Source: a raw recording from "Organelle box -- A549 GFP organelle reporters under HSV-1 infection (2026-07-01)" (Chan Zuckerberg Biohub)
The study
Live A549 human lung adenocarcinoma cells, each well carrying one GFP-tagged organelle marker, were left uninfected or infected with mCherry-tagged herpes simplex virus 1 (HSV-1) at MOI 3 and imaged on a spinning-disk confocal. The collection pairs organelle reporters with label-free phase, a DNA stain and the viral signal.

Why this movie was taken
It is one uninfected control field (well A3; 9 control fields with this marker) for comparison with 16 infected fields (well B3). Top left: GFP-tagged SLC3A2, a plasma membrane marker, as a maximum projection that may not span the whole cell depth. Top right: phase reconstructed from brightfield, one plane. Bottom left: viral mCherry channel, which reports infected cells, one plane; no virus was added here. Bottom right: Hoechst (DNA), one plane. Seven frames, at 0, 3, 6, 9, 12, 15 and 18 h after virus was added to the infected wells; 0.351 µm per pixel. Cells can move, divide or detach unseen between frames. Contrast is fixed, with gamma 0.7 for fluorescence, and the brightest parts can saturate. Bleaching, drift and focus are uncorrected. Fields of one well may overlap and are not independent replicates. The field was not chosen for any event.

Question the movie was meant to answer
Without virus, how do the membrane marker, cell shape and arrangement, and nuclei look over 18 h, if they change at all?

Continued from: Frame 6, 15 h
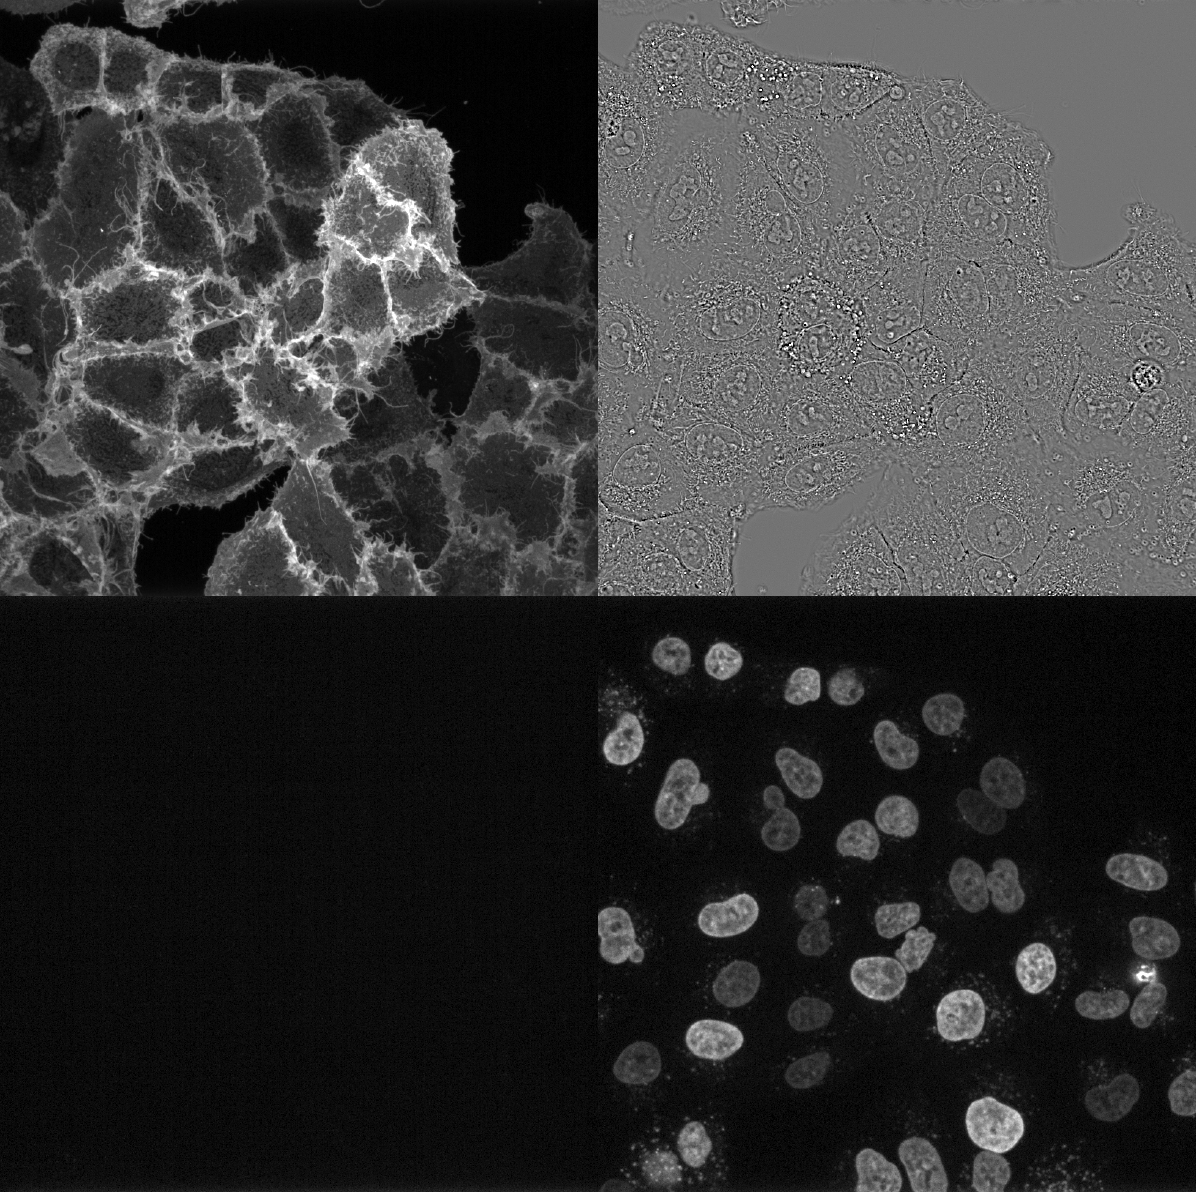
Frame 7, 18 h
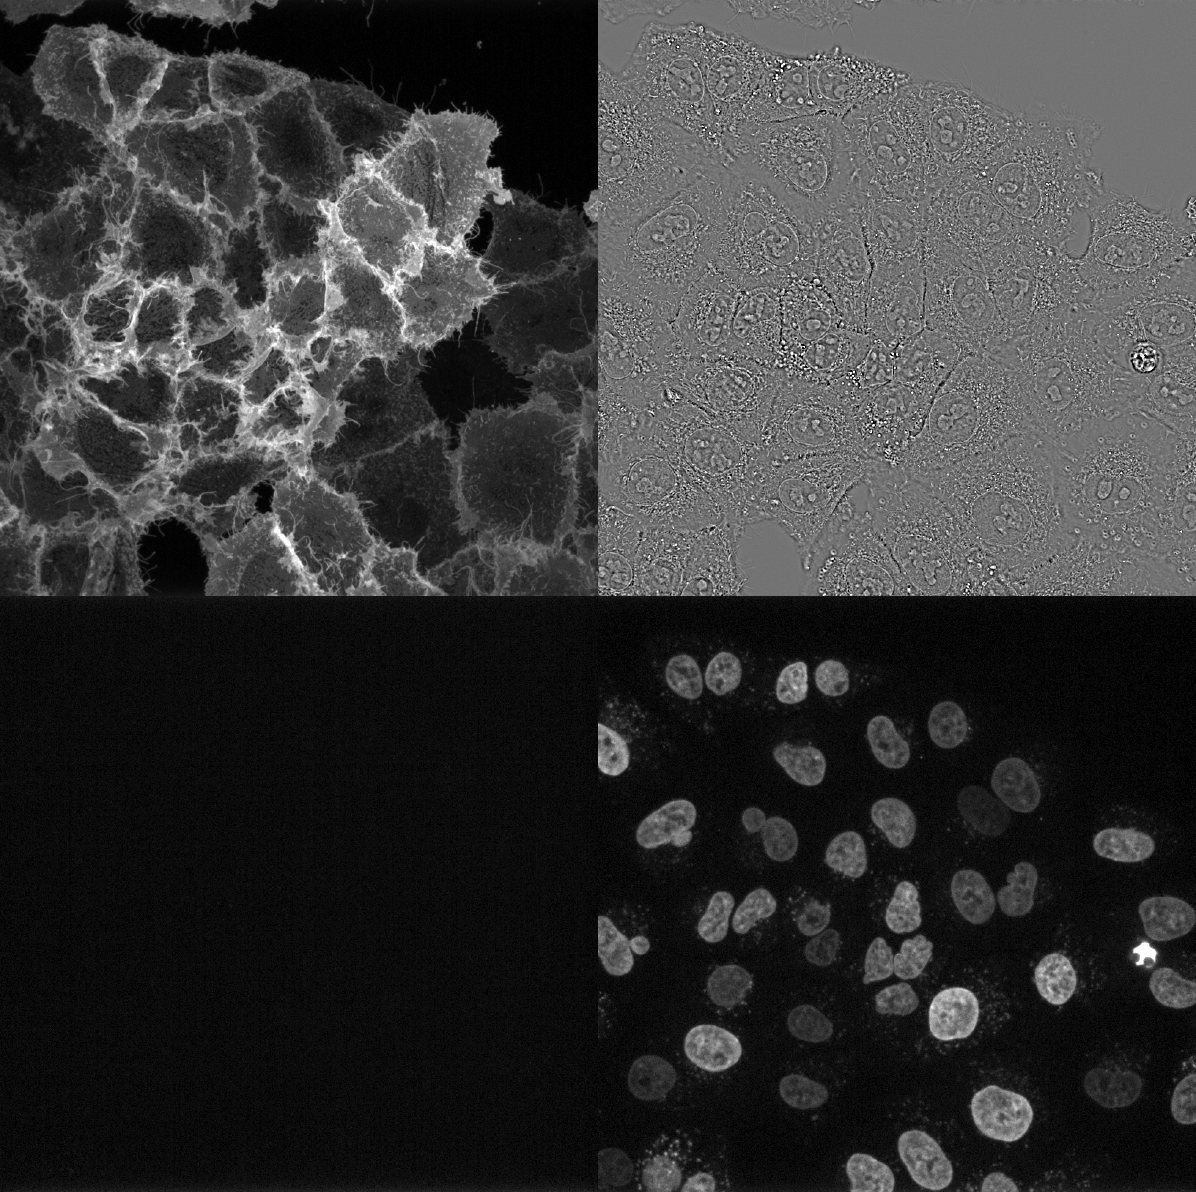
The island is still dividing while its cells spread into the remaining free space. One division is clear since 15 h: left of centre, a large bean-shaped nucleus has become two narrow ones in adjoining small cells outlined by SLC3A2-rich borders. A second is probable in the centre, where a broad nucleus has given way to two small ones where an SLC3A2-rich sheet had lain. Crowded daughters have more border per area, which probably explains the denser marker network there: the average signal over cell-covered area is unchanged since 15 h, so the field as a whole shows no rise in expression.

At the upper edge, the recent daughters' nuclei are larger or smoother. The outermost high-marker cell has pushed a broad sheet outward, and cells have nearly closed the lower gap. One of the two narrow nuclei near the apoptotic remnant is no longer visible; it may have left the field. The remnant's chromatin is still compact and bright.

Three nuclei keep their satellite lobes and the viral channel stays dark. Lobing, division and spreading are therefore all part of this field's uninfected baseline. So is a lingering dead-cell remnant, but it was there at 0 h, and no new death is clear within the 18 h.

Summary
These uninfected A549 cells run as a cycling epithelial sheet. SLC3A2 coats the surface and is strongest where neighbours abut. Cells round up, divide and respread while staying next to the sheet, and edge cells spread into free space, so cells cover about 54% of the field at 0 h and 84% at 18 h. Visible nuclei rise from about 25 at 0 h to more than 40 at 18 h, through division and probably some cells entering the field. New daughter pairs appear in every 3 h interval, about 17 in all counting probable ones. The clearest division begins outside the island: the low-marker cell is rounded at 6 h, anchored by retraction fibres around intensely stained chromosomes, and two low-marker cells lie there at 9 h. At the upper left corner, a metaphase-like cell at 12 h is a flat pair by 15 h. The two high-marker cells become three by 3 h and four by 9 h, and all four remain SLC3A2-rich at 18 h. Gaps between island and outliers largely close by 15–18 h. One apoptotic-looking remnant is present from 0 h to 18 h, no new death is clear, and the viral channel stays dark.

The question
Without virus, SLC3A2 stays at the cell surface throughout, with no wholesale loss or internalisation evident in the projection. Its average signal over cell-covered area changes by only about 5% between 0 and 18 h, so the rise across the whole field mainly reflects more area covered by cells. Its network becomes somewhat denser by 18 h, probably because more, smaller cells share borders. Cells change from an island with scattered neighbours (0 h) to a nearly continuous sheet (15 and 18 h). Nuclei multiply, condense at mitosis and re-form, and some are lobed throughout. Rounding, small paired nuclei and lobing therefore need no infection. The movie answers this clearly for this field, but only partly for the condition: it is one field with 3 h gaps. Two other control fields of the same well also fill in and keep a steady marker level per covered area, but they are not independent replicates. The movie cannot show what HSV-1 changes.

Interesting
1. By eye, strongly lobed nuclei make up roughly a third at 0 h and about a tenth at 18 h. Part of this is dilution by new nuclei: three lineages keep their satellites throughout, others disappear by dividing, and at least one nucleus becomes smoother as its cell spreads. An outline-based index falls much less here and shows no consistent fall in two other control fields, so confidence in a real decline is low. Test with 3D imaging of a lamin marker and lineage tracking.

2. Hoechst intensity diverges between lineages while falling overall. The median nucleus dims by about a quarter over 18 h, and other control fields dim too, so bleaching, dye dilution and more G1 cells may all contribute. The upper high-marker sisters are dim already at 3 h; later one partly recovers while the other keeps fading. The low-marker cell is the brightest at 0 h, and its probable daughter is still bright at 18 h. A minority of A549 cells export Hoechst through verapamil-sensitive transporters, with ABCG2 raised in those cells (PMC5354815, PMC2234429), so efflux may differ between lineages; a link to SLC3A2 is only a guess. Confidence is low, because focus also matters. Test with an ABCG2 inhibitor and a fixed-cell DNA stain.

3. The apoptotic remnant stays among living neighbours for all 18 h, first on the low-marker cell and later inside the closing sheet, with compact chromatin at 18 h. It may be engulfed but slowly digested, or merely stuck to them. Its Hoechst signal is blurred at 0 h and sharp from 6 h, so brightness changes partly reflect its height. Confidence is high that it persists, low on its location. Test with a pH-sensitive dye and z-stacks.

